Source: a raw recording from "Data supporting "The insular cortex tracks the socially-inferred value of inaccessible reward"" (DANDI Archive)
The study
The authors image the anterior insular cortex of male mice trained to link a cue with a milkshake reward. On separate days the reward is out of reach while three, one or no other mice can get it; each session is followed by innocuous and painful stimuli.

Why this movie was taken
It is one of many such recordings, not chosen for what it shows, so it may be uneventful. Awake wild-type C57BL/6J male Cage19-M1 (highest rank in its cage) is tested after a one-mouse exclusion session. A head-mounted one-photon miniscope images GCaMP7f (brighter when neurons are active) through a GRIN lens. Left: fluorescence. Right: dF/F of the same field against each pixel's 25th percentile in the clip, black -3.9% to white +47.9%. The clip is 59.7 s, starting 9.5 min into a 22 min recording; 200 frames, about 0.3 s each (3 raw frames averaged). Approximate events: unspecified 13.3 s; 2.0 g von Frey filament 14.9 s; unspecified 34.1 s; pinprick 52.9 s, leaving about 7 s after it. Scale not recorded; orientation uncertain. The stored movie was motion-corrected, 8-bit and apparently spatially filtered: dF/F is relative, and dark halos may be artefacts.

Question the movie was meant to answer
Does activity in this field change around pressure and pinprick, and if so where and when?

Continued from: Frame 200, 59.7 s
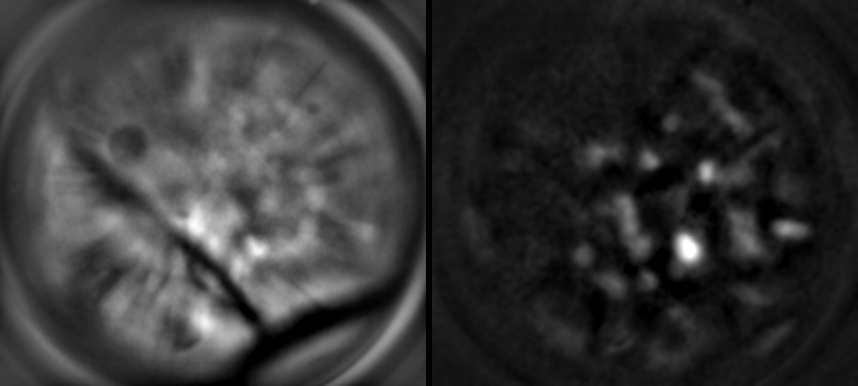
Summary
Neurons of the anterior insula fire in small, changing groups, and GCaMP7f reports their spiking as brightening that outlasts it. Most declines here take 3–9 s to halve, and similar in the same mouse on another day, so slow fading alone does not prove continued firing. Local recurrent excitation, long-range input and behaviour probably drive these groups together; the movie cannot separate them. Before any marked event (0–13 s), activity already passed between neighbouring cells through staggered ramps. Around the filament (14.9 s), a fork cell turned upward at 15.0–15.3 s and two more cells started near 15.9 s, while others continued earlier rises or faded. From 21 to 31 s, neighbours in one cluster traded the lead without a marked stimulus. Around the unspecified event at 34.1 s came one of the densest groups of onsets, including two vessel-side neurons starting at 34.5–34.8 s and climbing for 4–6 s. The cluster reactivated at 44–46 s, and an upper neuron peaked near 48.6 s. One cell switched on at 51.3 s, climbed through the pinprick (52.9 s) to about 55.8 s and stayed bright to 59.7 s as others joined. No local wave spanned the field; a uniform surge would be invisible, because the stored frames keep a constant mean.

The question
Partly. Activity changes around both stimuli, but in a few scattered neurons, and nothing shows that touch or pain caused it. For pressure, the best evidence is the fork cell's step from 15.0 s, peaking at 16.2 s; but it had a similar episode at 8–11 s, and the count of new onsets after the filament is ordinary for this clip. The same filament gave no excess of onsets in the same mouse on another day, nor in two trials of another mouse. For the pinprick, the cell on the cluster's vessel-facing flank climbs again from 53.7 s and stays bright, but it was rising by 51.3 s; small rises follow at 53.4–54.6 s and other cells join at 55–58.5 s. Comparable changes occur without marked stimuli (21–28 s, 44–48.6 s). With one trial each here, approximate event times and the clip's clearest tissue movement around 52–53.5 s, evoked coding remains unproven.

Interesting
1. The flank neuron started about 1.6 s before the pinprick mark and stayed bright for 7 s after it. This could reflect anticipation of the experimenter's approach, early contact or chance timing, later prolonged by pain or arousal. The early onset is clear, its meaning very uncertain. Video-timed real and sham approaches, repeated with randomised delays, would test it.

2. Neighbouring neurons often change in opposite directions (21.6–34.5 s, 46–48.6 s). Competing ensembles or lateral inhibition could do this, but one cell slowly clearing calcium while its neighbour starts firing, halos and overlapping cells could mimic it. I am moderately sure of the turnover, unsure of inhibition. Source extraction with background correction, then two-photon imaging with interneuron manipulation, would test it.

3. The upper neuron's extension brightened with its soma to 48.6 s, then by 52.2 s had lost about two thirds of its rise while the soma had lost about two fifths. It is probably a proximal dendrite clearing calcium faster, but blur or a changing halo could explain this. Two-photon imaging of sparsely labelled neurons could compare soma and dendrite kinetics.

